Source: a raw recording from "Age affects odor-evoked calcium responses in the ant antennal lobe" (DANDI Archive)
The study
The authors image calcium in the antennal lobe of living clonal raider ants (Ooceraea biroi) given general odorants, alarm pheromones or paraffin oil solvent, to ask whether odour coding differs between young, nurse-like ants (about two weeks old) and older, forager-like ants (about two months old).

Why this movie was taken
It is one recording of many in that collection, not chosen for what it shows, and may be uneventful. An 18-day-old worker is given 48% ethylpyrazine, a general odorant, triggered from 2.4 to 7.4 s. GCaMP6s in Orco-positive olfactory sensory neurons reports calcium in their axons in the glomeruli. Right antennal lobe; up is lateral, right is anterior, though the picture may be rotated or mirrored. Top row: mean of 4 planes 25-70 µm deep; bottom row: mean of 4 planes 85-130 µm deep. Left: fluorescence, with separate contrast for each row. Right: change from the mean of the first 3 volumes (dark grey none, brighter a rise, black a fall). 40 two-photon volumes, 1.21 s apart, 0 to 47.18 s; 0.385 µm per pixel. Only 8 of 33 planes are used, so other glomeruli are missed. Planes are aligned in x and y, but depth motion remains: flicker or lobe-wide mottling can be depth shifts, and slow dimming can be bleaching.

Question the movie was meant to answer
Does calcium in the glomeruli change around the ethylpyrazine stimulus in this young ant, and if so, where, when and in which direction?

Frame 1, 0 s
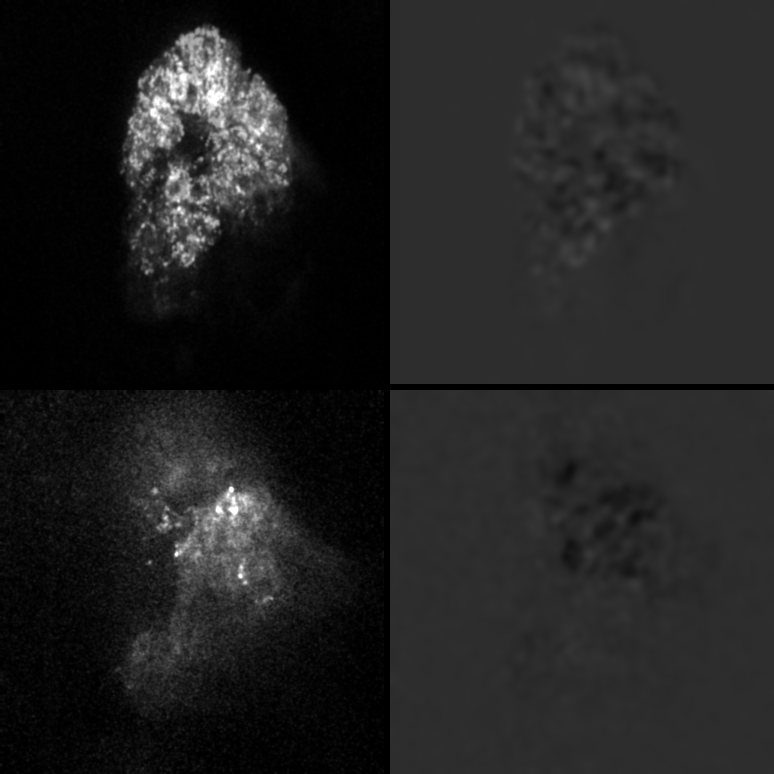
The antennal lobe is at rest before the odour, with its sensory axons holding basal calcium. Olfactory sensory neurons run from the antenna into the lobe, where axons expressing the same odorant receptor generally converge on a glomerulus and synapse onto projection neurons and local interneurons. In insects generally, Orco partners with each tuned receptor to form an odour-gated cation channel. Binding depolarises the neuron, spikes reach the terminals and calcium enters to drive transmitter release. GCaMP6s reports that presynaptic calcium, so it shows the input to the lobe rather than its output.

In the shallower planes, granular axon terminals fill closely packed glomeruli around a dark core, probably tracts and neurites lacking labelled endings. The deeper planes are dimmer, partly from light scattering, with a few bright puncta that may be axon swellings.

Ethylpyrazine should test whether a particular subset of these glomeruli is recruited. No glomerulus stands out now: the change map shows only fine light-dark mottling, plus slightly low patches in the deeper lobe that could be small depth shifts. Because this volume helps define the baseline, near-zero change is partly built in, so the map cannot show how active the axons are at rest.

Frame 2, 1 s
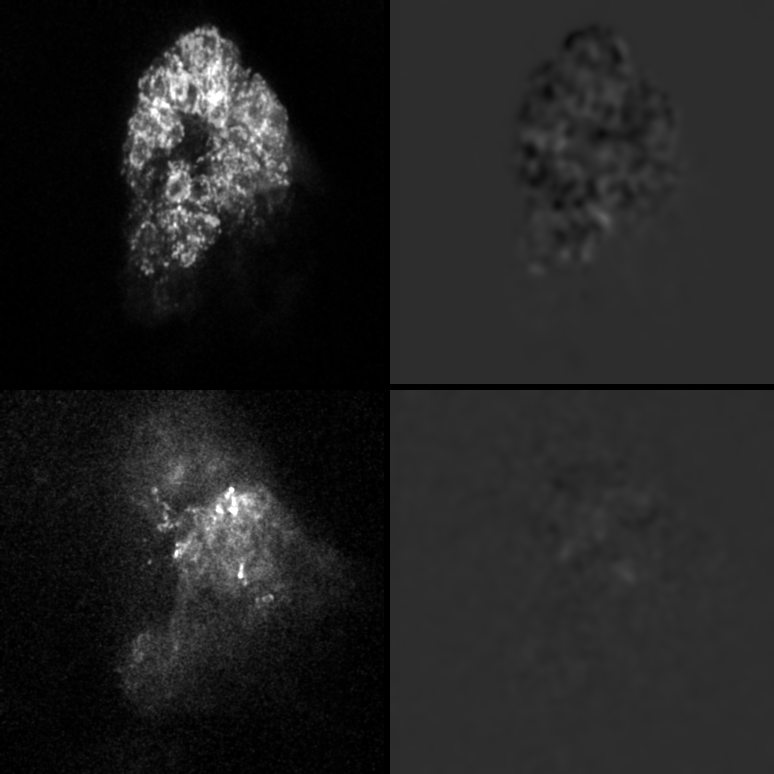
The antennal lobe is still in its pre-odour state, about 1.2 s before the trigger, and its sensory axons show no organised calcium response.

The low patches in the deeper lobe have nearly vanished, while the shallower glomeruli now carry more scattered dips, especially along the lobe's edge. These dips and a few small rises form a fine grain that does not fill whole glomeruli, as shared input from axons expressing one receptor would be expected to do. The deep axon swellings also look sharper and slightly different in shape, so the tissue has probably moved a little in depth. Spontaneous firing in individual axons could contribute, but cannot be separated from that movement here.

This volume also helps define the baseline, so these fluctuations give a sense of the background that any ethylpyrazine response must exceed, ideally by persisting across a whole glomerulus for several volumes.

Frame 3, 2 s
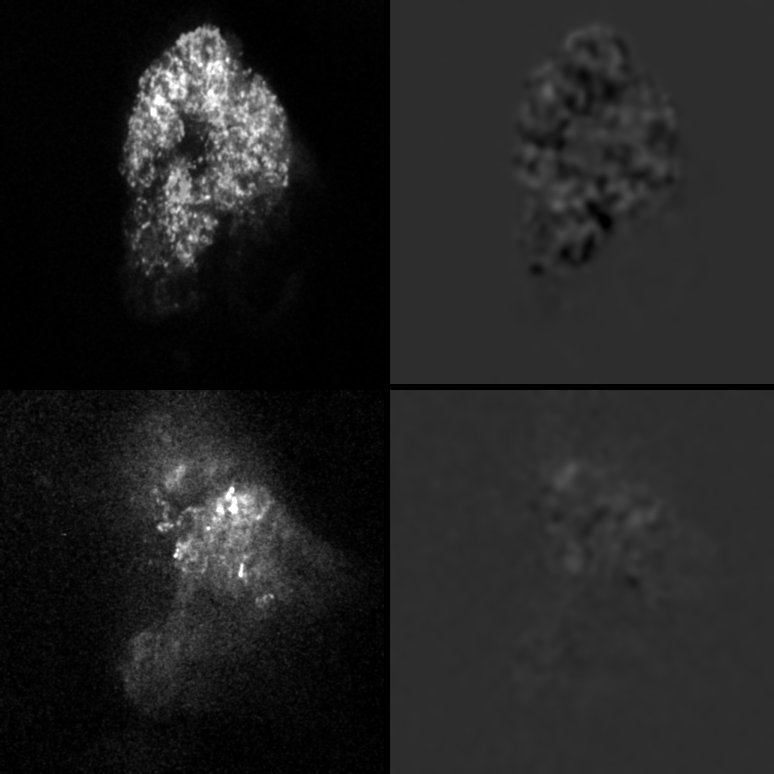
The antennal lobe has reached the odour trigger without a recognisable ethylpyrazine response in its sensory axons. This volume starts at about 2.4 s, and odour still has to travel to the antenna, bind receptors and drive calcium into the terminals, so little response is expected yet.

The strongest change is a set of small dips along the tapered, probably medial, edge of the shallower lobe, where several spots were raised a volume earlier. The shallower glomeruli also lose their ringed outlines and look more evenly granular. In other hymenopterans, sensory axons mainly fill a glomerulus's outer layer, so a slice through its middle would show a ring and one nearer its surface a filled patch. A depth shift therefore explains these dips better than inhibition of the axons, and probably also the faint rise in the deeper lobe.

This volume completes the baseline, which mixes these depths and partly forces such opposite-signed swings.

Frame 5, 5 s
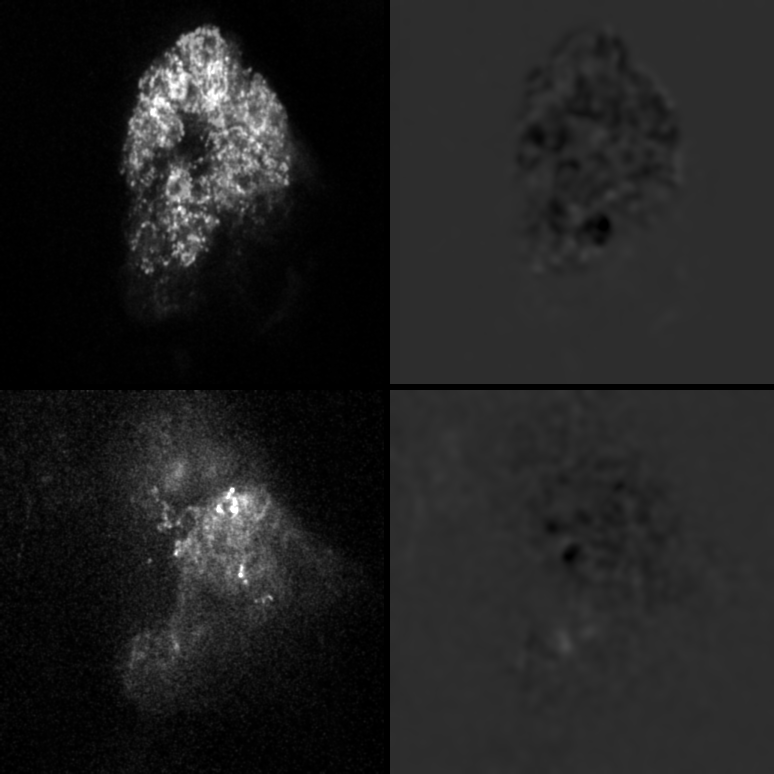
The sensory axons still show no clear calcium rise filling a glomerulus, although the odour has been triggered for about 2.4 s. GCaMP6s generally rises within a few hundred milliseconds, so if ethylpyrazine has reached the antenna, strong input to these glomeruli should be starting to appear.

Instead, the volume at about 3.6 s kept a weaker version of the earlier mottling, and now the shallower lobe dips broadly. The strongest falls are two compact patches, one at the probable posterior edge and one near the tapered medial end. Reduced firing or presynaptic inhibition could lower axonal calcium there. However, the ringed glomerular outlines have returned and the deep axon swellings have changed shape, so another depth shift is more likely.

In the deeper lobe, a small rise appears beside the separate medial cluster, where an axon-like spot brightens. It is a candidate response, but one volume cannot separate recruitment from an axon moving into the imaged planes.

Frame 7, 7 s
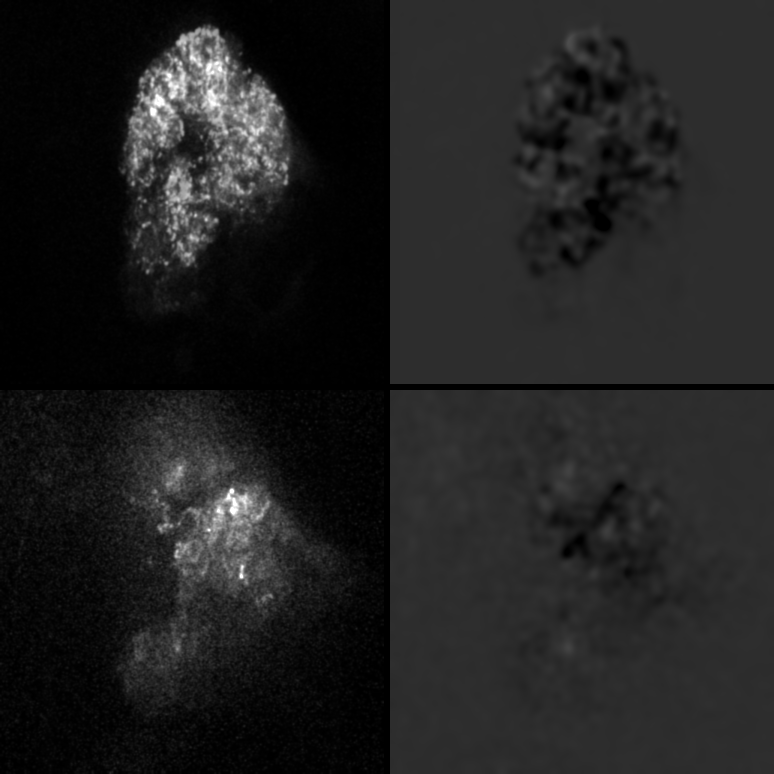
Near the end of the odour pulse, the sensory axons still show no strong calcium rise filling a glomerulus. Instead, falls spread through the shallower lobe, modest at about 6 s and abruptly deeper in this volume.

Ethylpyrazine could lower terminal calcium by reducing firing or by recruiting GABAergic presynaptic inhibition, which is known in other insects. However, the falls form irregular blotches and cross-lobe streaks with small rises between them. Their arrangement, with terminals at the tapered medial end dropping out, closely repeats the one seen at 2 s, before odour could act, and the deep axon swellings change shape. Probably the brain has swung back to the depth it had then; whether the odour made the ant move cannot be told. A lobe-wide dimming of a few per cent, perhaps partly bleaching, deepens the falls.

The deep spot beside the medial cluster stays slightly raised in the same place for a third volume, so recruitment of a few axons is a little more plausible than at 5 s. It is still small and does not grow, and a lasting depth offset could explain it; a decline soon after odour offset would strengthen the case.

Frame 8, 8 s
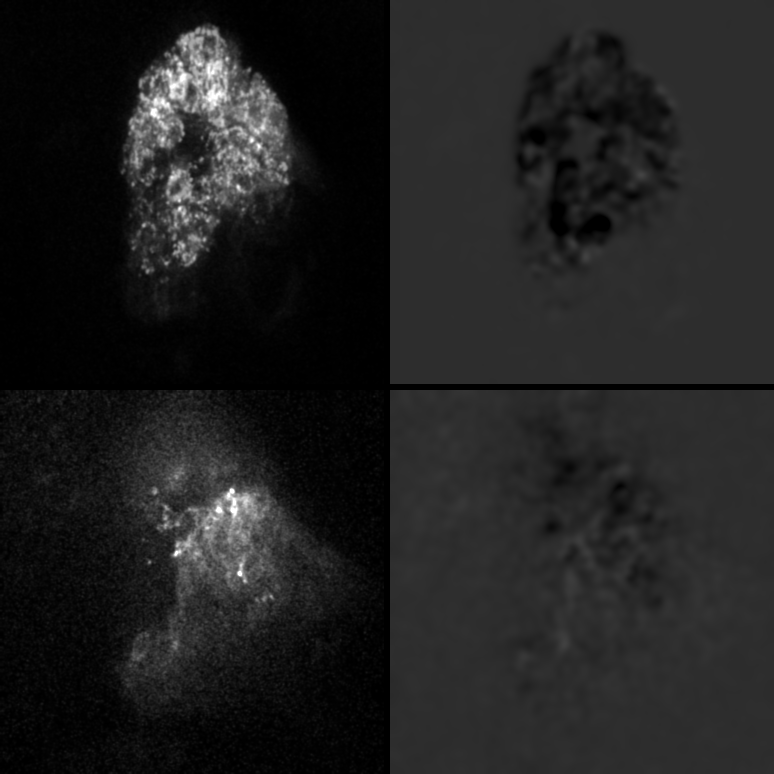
About 1 s after the odour pulse ended, the sensory axons show no off-response, and no glomerulus has gained calcium as a whole. In the shallower lobe, the scattered falls have regrouped: small rises mostly fade, while the deepest falls form compact patches near the tapered medial part, one stretched along a glomerulus and one at the neighbouring notch. The notch has stayed low across two volumes, so suppressed terminal calcium remains possible there. However, this fall shifts position as the lobe's edge loses labelled terminals, and glomerular rings sharpen elsewhere, so movement in depth is still the likelier cause.

The deep candidate beside the medial cluster now looks less like recruited axons. Its compact rise has thinned into a faint streak along the probable axon tract joining the cluster to the main lobe, and other thin rises appear along fibres. Deep glomerular outlines blur at the same time, so fibres have probably shifted into the imaged planes; its decline after odour offset is therefore weak evidence for a response.

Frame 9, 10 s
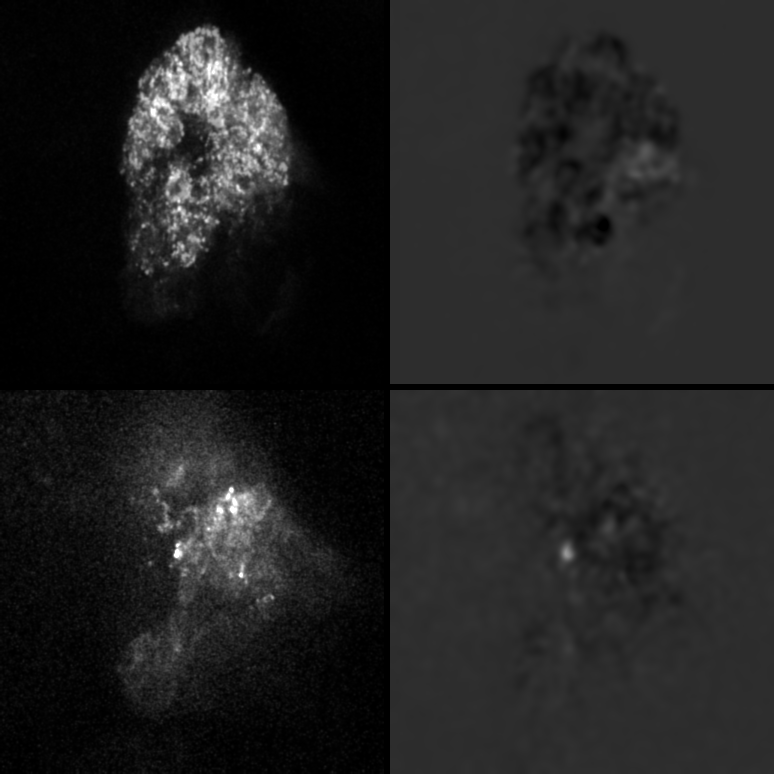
Ethylpyrazine input now probably reaches a group of sensory axons: calcium rises together across a patch about one or two glomeruli wide at the probable anterior-medial edge of the shallower lobe. It appears within one volume and is the first rise broad and coherent enough to suggest shared receptor input. Movement is a poor explanation, because the rest of the lobe is sliced almost exactly as at 6 s. Between those two volumes the patch gains about 17%, while sites elsewhere average no change.

At about 9.7 s the rise lags the trigger's start by some 7 s and its end by 2 s. Slow delivery is likely: in another ethylpyrazine trial of this ant, and in two other young ants, a patch at a similar anterior site also brightens around 8 to 11 s. An off-response cannot be excluded from timing alone.

In the deeper lobe, an axon swelling where the tract meets the main neuropil brightens sharply. A similar deep swelling also rises at this time in an older ant given only paraffin oil, so it is not good evidence for odour input. The long shallow fall has largely faded, arguing against sustained inhibition there, although the notch remains low for a third volume.

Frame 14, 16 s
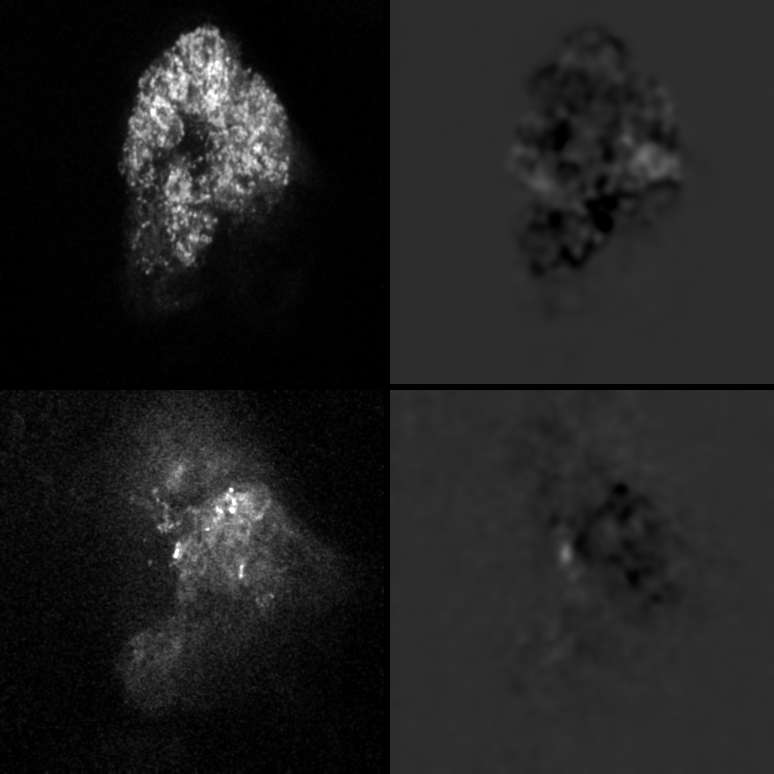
The anterior-medial axons have a sustained calcium rise, best explained by ethylpyrazine input. Relative to the rest of the lobe, the patch climbs from about 23% at 10 s to 33 to 37% between 11 and 16 s, and becomes more compact at the lobe's edge. The slice at 16 s resembles those at 2 to 7 s, when the same axons were only about 7% up, so a held depth offset cannot supply most of the rise. There is no decay some 8 s after the trigger ended, although GCaMP6s usually decays within seconds once firing stops. Odour lingering near the antenna or prolonged receptor-neuron firing could sustain it; the movie cannot separate them.

The tissue elsewhere shows movement as well. A weaker rise builds at the opposite, posterior edge, a site already raised at 2 to 4 s in a similar slice, while the tapered medial end stays low and the notch fall enlarges. In the deeper lobe, the tract to the medial cluster blurs and darker patches spread through the main neuropil, as a slow drift or tilt would produce. The deep axon swelling stays raised but fades from its 12 to 13 s peak.

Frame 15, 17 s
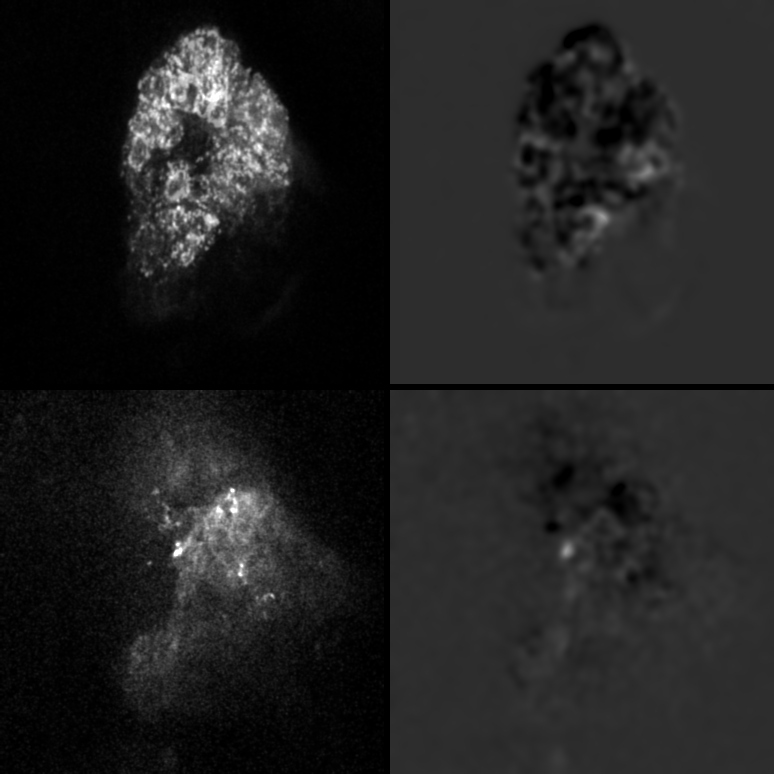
The antennal lobe has probably moved abruptly in depth, while the anterior-medial sensory axons keep their raised calcium about 10 s after the pulse. In the shallower lobe, falls spread through the lateral glomeruli within one volume while glomerular rings sharpen, as expected if the planes now cut through glomerular middles rather than their terminal-rich surfaces.

Bright terminals reappear beside the notch, turning much of its edge from a deep fall to an arc-shaped rise. This weakens the suppression I considered at 8 s: release from inhibition could raise calcium, but would not also redraw outlines across the lobe.

The anterior-medial patch breaks into a partial ring with a lower centre, as the new slice redraws it. Its core nevertheless stays about 36% above baseline relative to the rest of the lobe, the same as at 16 s, so the response outlasts the jump. In the deeper lobe, the tract to the medial cluster sharpens and nearby axon spots dim, while the swelling at the tract junction remains raised, a weak candidate at most.

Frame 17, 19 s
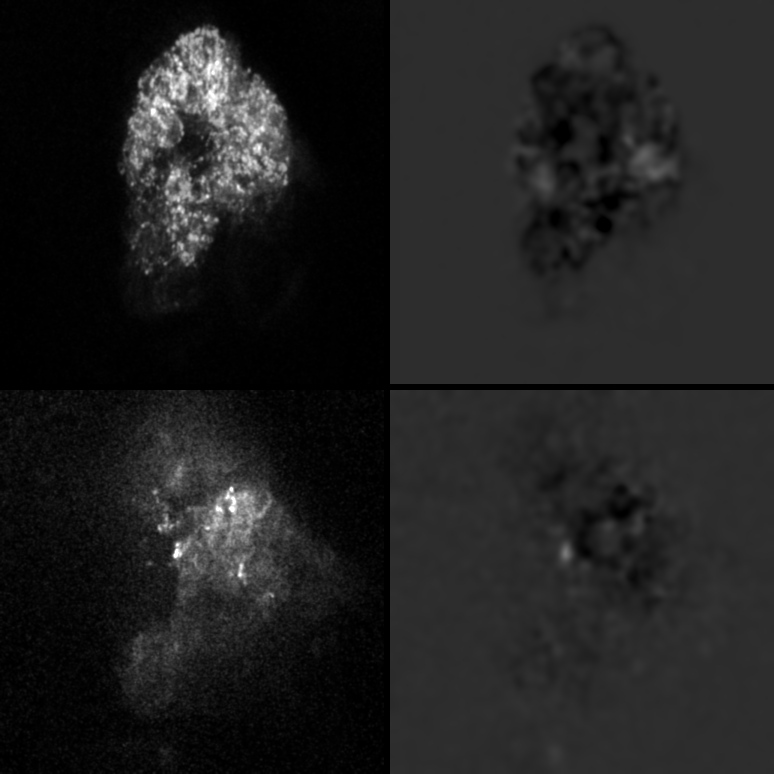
The antennal lobe has probably slipped back towards its depth at about 16 s. The sensory axons largely hold the 17 s pattern for one volume, with the notch rise already weakening. Then glomerular rings blur, the lateral falls lighten, the notch terminals drop out again to leave compact falls, and the posterior rise returns. So much reversing together fits movement better than separate changes in axonal firing.

The anterior-medial patch behaves differently: it stays raised at both apparent depths, as a partial ring and now filled again, and its strength relative to the lobe is hardly changed, about 35%. Terminals concentrated in the glomerular rim could give both shapes, so this strengthens the case for raised calcium there. Still, there is no clear decay about 12 s after the odour pulse, which suggests lingering ethylpyrazine or prolonged firing.

In the deeper lobe, the tract blurs and a dark ring appears around one probable glomerulus, again probably a shifted slice. The axon swelling remains raised, about as much as at 16 s.

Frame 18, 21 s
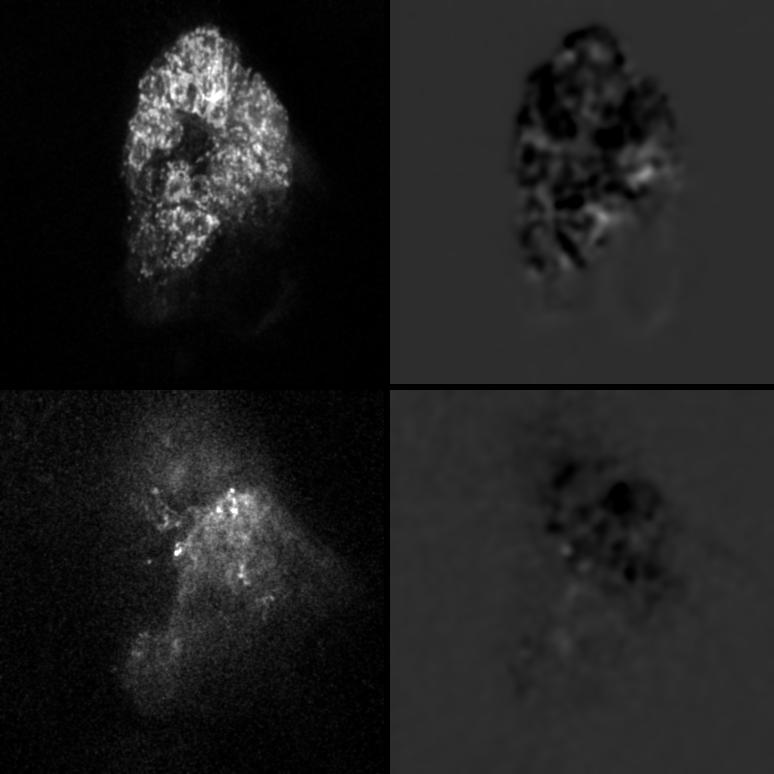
The antennal lobe has probably swung in depth again, back to a state like that at 17 s, about 13 s after the ethylpyrazine pulse. The shallower lateral glomeruli show crisp rings and deep falls, notch terminals return as a forked rise, and the posterior rise disappears. A faint curved outline, perhaps of unlabelled tissue, also strengthens beyond the lobe's anterior-medial edge. Axonal calcium signalling would not reveal such a border, so this is strong evidence that different tissue has entered the planes.

The anterior-medial rise is concentrated into a bright streak, while its outer part returns close to baseline. Its shape therefore depends on depth. Its strength does not fall with it: averaged over the patch's core, the axons remain about 39% above baseline relative to the lobe, as strong as at 16 and 17 s. The narrowing is re-slicing of a region that is still responding, not the end of the response.

In the deeper lobe, the axon swelling loses most of its rise as a broad dark patch grows and spots sharpen in the medial cluster, so focus probably explains that candidate.

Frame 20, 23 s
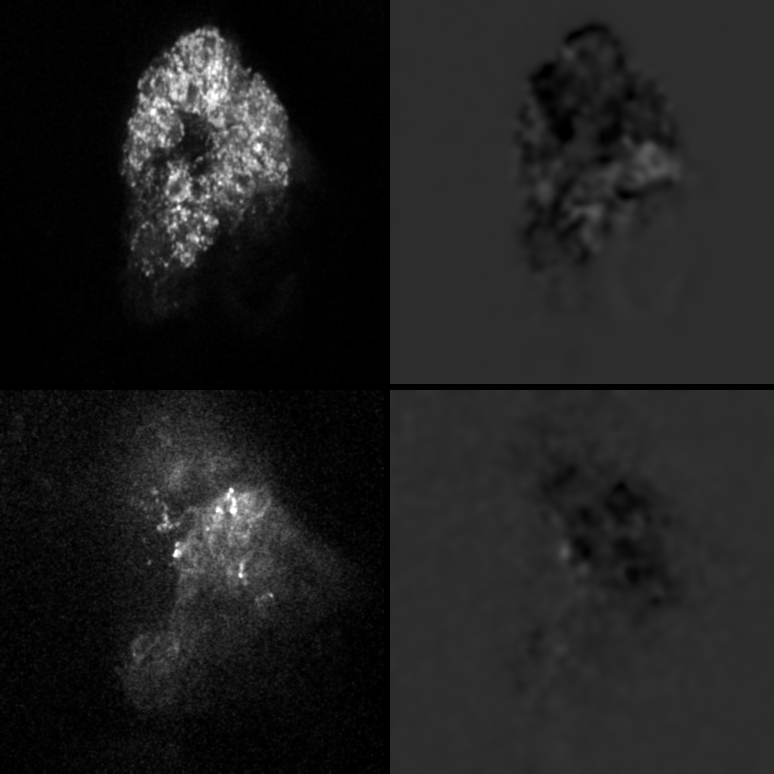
The antennal lobe probably drifts back from its 21 s depth over two volumes, while its anterior-medial axons keep their raised calcium about 16 s after the ethylpyrazine pulse. In the shallower lobe, lateral falls lighten stepwise, glomerular rings blur and the faint border beyond the anterior-medial edge weakens, all reversing together as returning tissue would.

The anterior-medial rise becomes a broad patch again, first around the streak and then across about a glomerulus, with a weaker band reaching inward. It stands about 32% above baseline relative to the lobe. A narrow fall along its medial border, where a rise is paired with a fall at an edge, shows some displacement. Displacement alone is not enough, since the slice now resembles the early volumes in which these axons were near baseline. Refilling as the slice returns fits a lasting calcium rise.

In the deeper lobe, the large fall breaks into smaller patches, while the rise near the tract junction stays small and local, adding little evidence for recruitment.

